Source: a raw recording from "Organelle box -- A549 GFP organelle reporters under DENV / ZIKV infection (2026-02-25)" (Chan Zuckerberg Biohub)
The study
Live A549 human lung adenocarcinoma cells, each well carrying one GFP-tagged organelle marker, were filmed in 3D on a spinning-disk confocal in two uninfected wells, one dengue-infected well and one Zika-infected well. For this marker there are 9 dengue, 8 Zika and 17 uninfected fields.

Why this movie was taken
It is one field of the dengue well (C3), part of a systematic collection and not chosen for what it shows, so it may be uneventful. Left: GFP-tagged NCLN, an endoplasmic reticulum marker, as a maximum projection that may not span the full cell depth (gamma 0.7, fixed contrast; brightest parts can saturate). Right: label-free phase of the same field, one plane. 0.352 µm per pixel. Only 4 frames, at 0, 6, 12 and 18 h after the first; filming began a few hours after virus was added, dose not given. No channel shows which cells are infected. Cells may move, divide or detach unseen between frames. Bleaching, drift and focus are uncorrected. Fields of one well may overlap and are not independent replicates.

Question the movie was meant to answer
Does the distribution or brightness of the ER marker, or the cells' shape, number or phase appearance, change over 18 h in the dengue well, and does any change differ from the uninfected and Zika wells?

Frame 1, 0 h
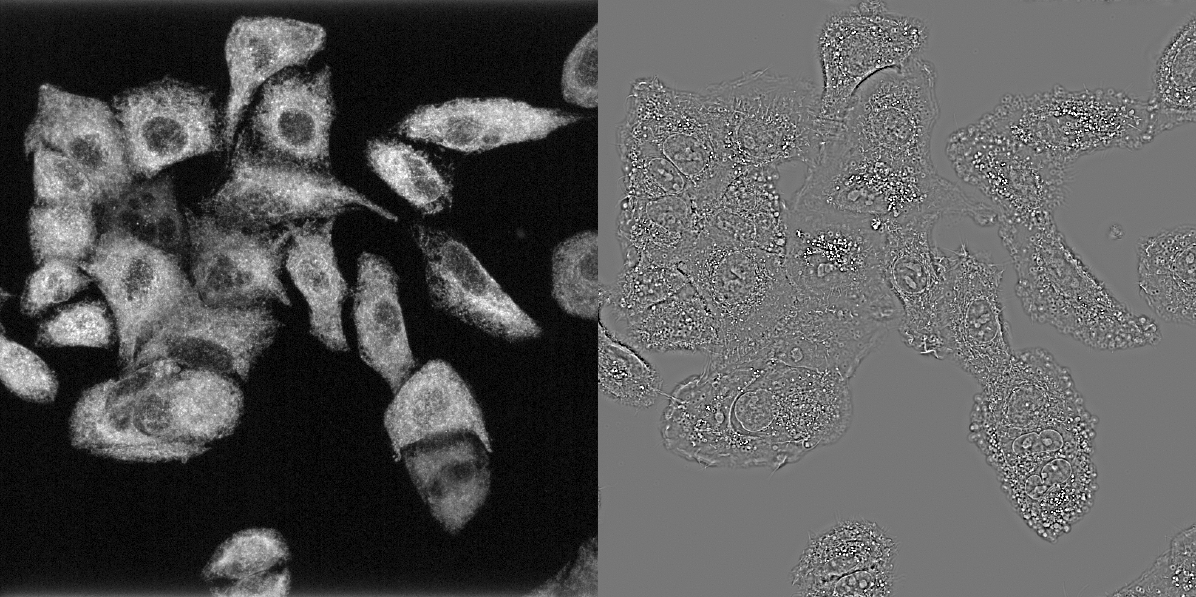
These A549 cells are lung epithelial tumour cells carrying GFP on NCLN (nicalin), a membrane protein of the endoplasmic reticulum. From other work, nicalin pairs with NOMO and TMEM147 in a complex that joins the Sec61 translocon and helps multi-spanning membrane proteins insert (PMC7505659). The ER is also where dengue works: its RNA is translated there into one membrane-threaded polyprotein, its replication complexes sit in pockets of ER membrane, and new virions bud into the lumen. The film asks whether that takeover visibly redistributes the marker or harms the cells.

For now the ER looks ordinary. NCLN fills the cytoplasm around darker nuclei, is densest near the nucleus, and thins into a lacy network at spread edges, as in the elongated cell at the right of the close-up. The cells form a loose island with open substrate around it; most are flat and adherent, some spindle-shaped, with intact nuclei and nucleoli in phase and many refractile granules, probably vesicles or lipid droplets. On the lower edge two cells overlap, one rounded in outline within the spread margin of the other. Marker level differs between neighbours: one cell within the island is dim, and so is the lower part of the cluster below it, where phase shows several nuclear profiles and so probably more than one cell, beneath a bright neighbour. Uneven expression or cell thickness could explain this as easily as virus. Only hours after inoculation, nothing here identifies an infected cell.

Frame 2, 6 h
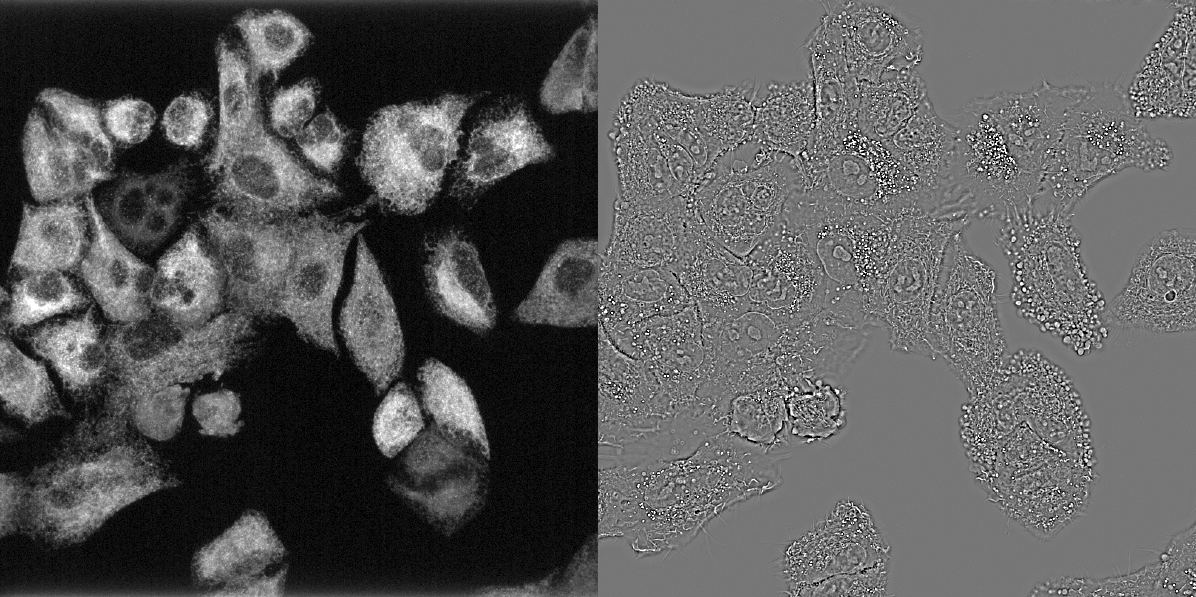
The population is still moving and probably dividing, with no clear sign of viral damage. Neighbouring small cells now sit where single larger cells were, in two pairs at the top of the island and in the isolated cluster below it, where the bright cell appears to have become two beside its dim partners. That fits mitosis, though six-hour gaps leave ancestry uncertain. Where the two overlapping cells lay on the lower edge, two rounded cells now sit side by side, with uneven phase edges, small protrusions on one, and NCLN filling them without a clear nuclear gap. They could be the daughters of one cell finishing division, the same two cells rounded up, or cells blebbing and dying. A broad, spread cell now occupies open substrate beside them.

The dim cell within the island stays about as dim as before and shows several dark nuclear profiles, favouring stable low expression over a progressive viral effect. NCLN forms dense juxtanuclear patches or crescents in more cells than at 0 h (about eight sharp patches in the field, against three), and one cell contains dark holes, perhaps vacuoles or nuclear lobes. Neither is specific to dengue, and most cells keep an ordinary ER.

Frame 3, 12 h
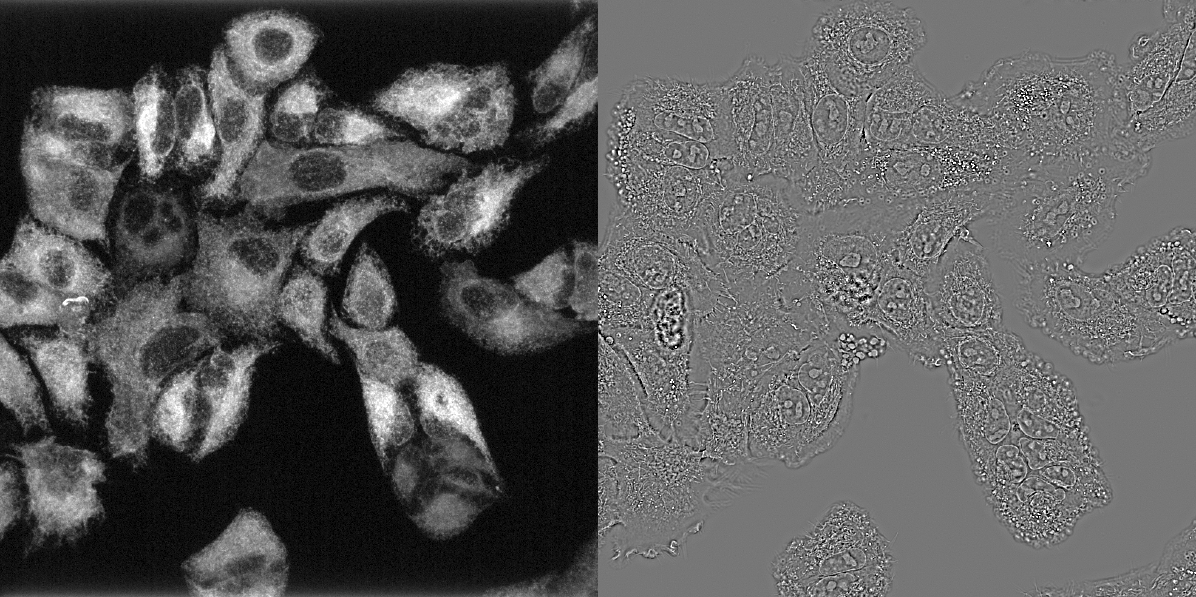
The ER is drawing together beside the nucleus in a growing minority of cells, while the population keeps growing. NCLN is packed into a dense mass on one side of the nucleus in both pairs at the top of the island, in the lower-edge pair and in the bright cells of the cluster below, and the remaining cytoplasm of several is thin and lacy. The field now holds about twelve sharp patches. In other work flaviviruses, dengue included, concentrate host ER into perinuclear replication compartments (PMC10754076), so infection is a plausible cause; compact, thicker cells could look similar, and nothing here marks virus. One upper cell has several dark profiles opposite its mass, either nuclear lobes or vacuoles.

The two rounded cells on the lower edge have apparently flattened into an adjacent pair, each with its own nucleus in phase, so late division now fits them better than death. The two small round cells at the top of the island have likewise respread side by side. In the close-up, paired smaller cells replace the spindle cell and part of the broad sheet beside it, probably through further divisions. The dim group in the lower cluster now shows several separate dim bodies, as if low expression had been inherited through division; the lobed dim cell remains dim.

Some cells may be dying. Two dense, granular bodies now overlie the island in phase, one beside a curled NCLN-bright fragment, and blebs cluster near the respread pair. The earlier hole-containing cell beside the dim one can no longer be identified; it may have died or moved. Occasional death also occurs in uninfected cultures.

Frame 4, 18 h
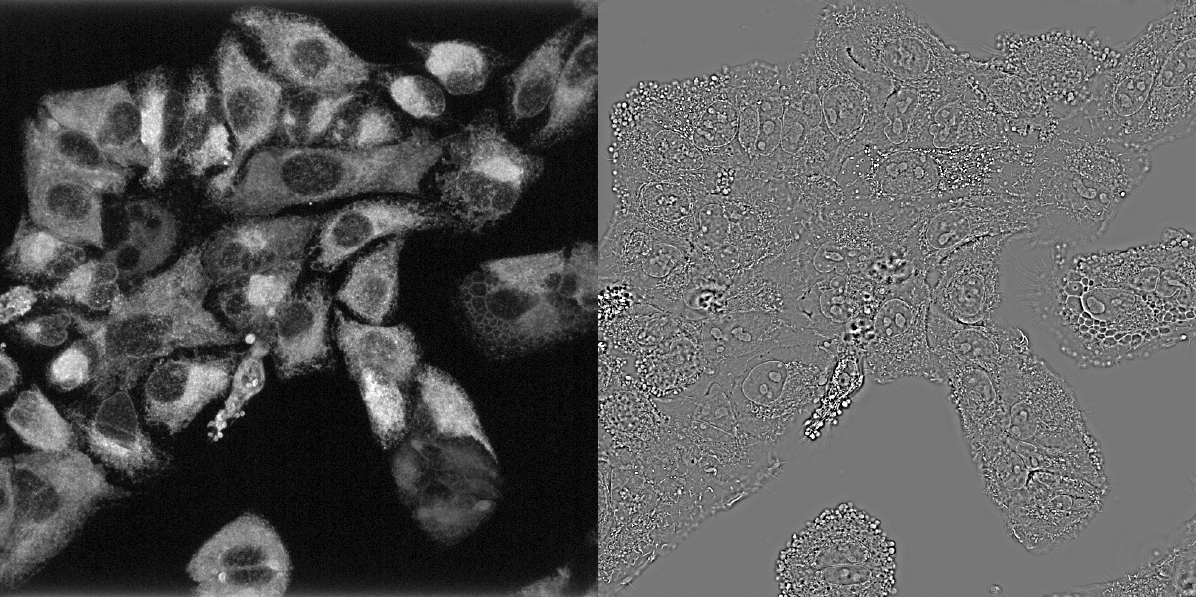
One cell has become strikingly vacuolated. The cell beside the right margin was free of large vacuoles at 12 h, with a dense NCLN patch beside its nucleus, but now holds a honeycomb of vacuoles roughly 2 to 6 µm across, clear in phase, with NCLN in the thin walls between them. Either the ER lumen has swollen, or endolysosomal vacuoles have squeezed normal ER into the gaps; a membrane marker at this resolution cannot separate these. In other work, Zika can cause massive ER-derived vacuolation and paraptosis-like death (PMC6971992), so infection is plausible here, but one cell without a viral marker is weak evidence.

Death is now clearer: a shrunken, blebbing NCLN-bright cell hangs off the lower island edge, possibly one of the respread pair, and another granular remnant lies at the left margin. Yet growth probably continues, since two compact cells replace the large upper cell with several dark profiles.

The juxtanuclear NCLN masses have multiplied: about 21 sharp patches now, against about 12 at 12 h, while typical marker level across the cells has fallen by about 15%. ER is probably being gathered into the masses at the expense of the periphery, though bleaching or thinning cells could add to the fall. Many neighbours, including the large elongated cell, keep an ordinary ER, so the response is patchy. Three uninfected fields show 2 to 12 such patches at this time, the most in a crowded one, so crowding contributes but an infection effect is plausible.

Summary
NCLN (nicalin) belongs to an ER complex that, from other work, helps multi-spanning membrane proteins insert. Dengue uses the same organelle for translation, replication and budding, so ER remodelling was a plausible outcome. At 0 h the A549 cells formed a loose, adherent island with NCLN spread through the cytoplasm and thinning into a network at spread edges. By 6 h, small paired or rounded cells suggested division. By 12 h the two rounded cells on the lower edge were probably the flattened nucleated pair seen there, favouring division over death. The island became more crowded through probable division, with some cells possibly migrating in. Dense granular bodies suggested death at 12 h, and a shrunken, blebbing cell made it clearer at 18 h. Compact NCLN masses beside nuclei increased throughout, from about 3 sharp patches at 0 h to 8, 12 and 21, and one marginal cell was strikingly vacuolated at 18 h. Most cells remained attached, many with an ordinary ER.

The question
Within this field, yes: NCLN distribution changes in a minority of cells, through dense juxtanuclear masses and one vacuolated cytoplasm. Median marker level across the cell area falls about 30% over 18 h while the whole-field signal is nearly unchanged; bleaching is uncorrected and cells may thin. Cell cover rises from about 59 to 76% in phase, and a few cells appear dead or dying at 12 and 18 h.

The comparison is partly answered, by one further dengue field, one Zika field and three uninfected fields. Sharp NCLN patches rise from 0 to 14 in the other dengue field and from 4 to 26 in the Zika field, against 1 to 4, 3 to 2 and 3 to 12 in the uninfected ones, the last crowded. At 18 h they fill 1.4 to 2.5% of cell area in infected fields and 0.1 to 0.75% in uninfected ones. Median marker falls 12 to 14% in the other infected fields and 6 to 10% in the uninfected, which reach 73 to 83% cover. The Zika field also has cells with very bright NCLN globules, not seen in either dengue field. Infection probably drives much of the ER gathering, but these few fields come from single infected wells, crowding contributes, and infected cells are unidentified.

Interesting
1. The vacuolated cell at 18 h has phase-clear compartments separated by thin NCLN-containing walls. This could be swollen ER or endolysosomal vacuoles squeezing ER between them. Vacuolation is certain, and no such honeycomb was seen in the five other fields viewed; its origin and any viral link are not certain, and six-hour gaps leave the cell's history incomplete. Staining for viral envelope, double-stranded RNA, an ER-lumen marker and LAMP1 would test this.

2. The dim cell within the island keeps low NCLN from 0 to 18 h and several dark nuclear profiles, so it may be a lobed or multinucleate cell with stably low reporter expression. The dim group in the lower cluster also stays dim while appearing to divide, as inherited low expression would. I am fairly confident both persist, less so of their nuclear structure and ancestry. DNA and lamin staining with frequent imaging would test this.

3. Dense NCLN masses beside nuclei could be clustered ER; in other work flaviviruses, dengue included, concentrate ER into perinuclear replication compartments (PMC10754076), and perinuclear ER signal rises in dengue-infected cells over 20 h (PMC9640912). They could also be thicker cytoplasm in compact cells. I am fairly sure they increase, moderately sure infection contributes. Full-depth volumes with a cytosolic reference, electron microscopy and viral staining, compared at matched density with uninfected cells, would separate these.

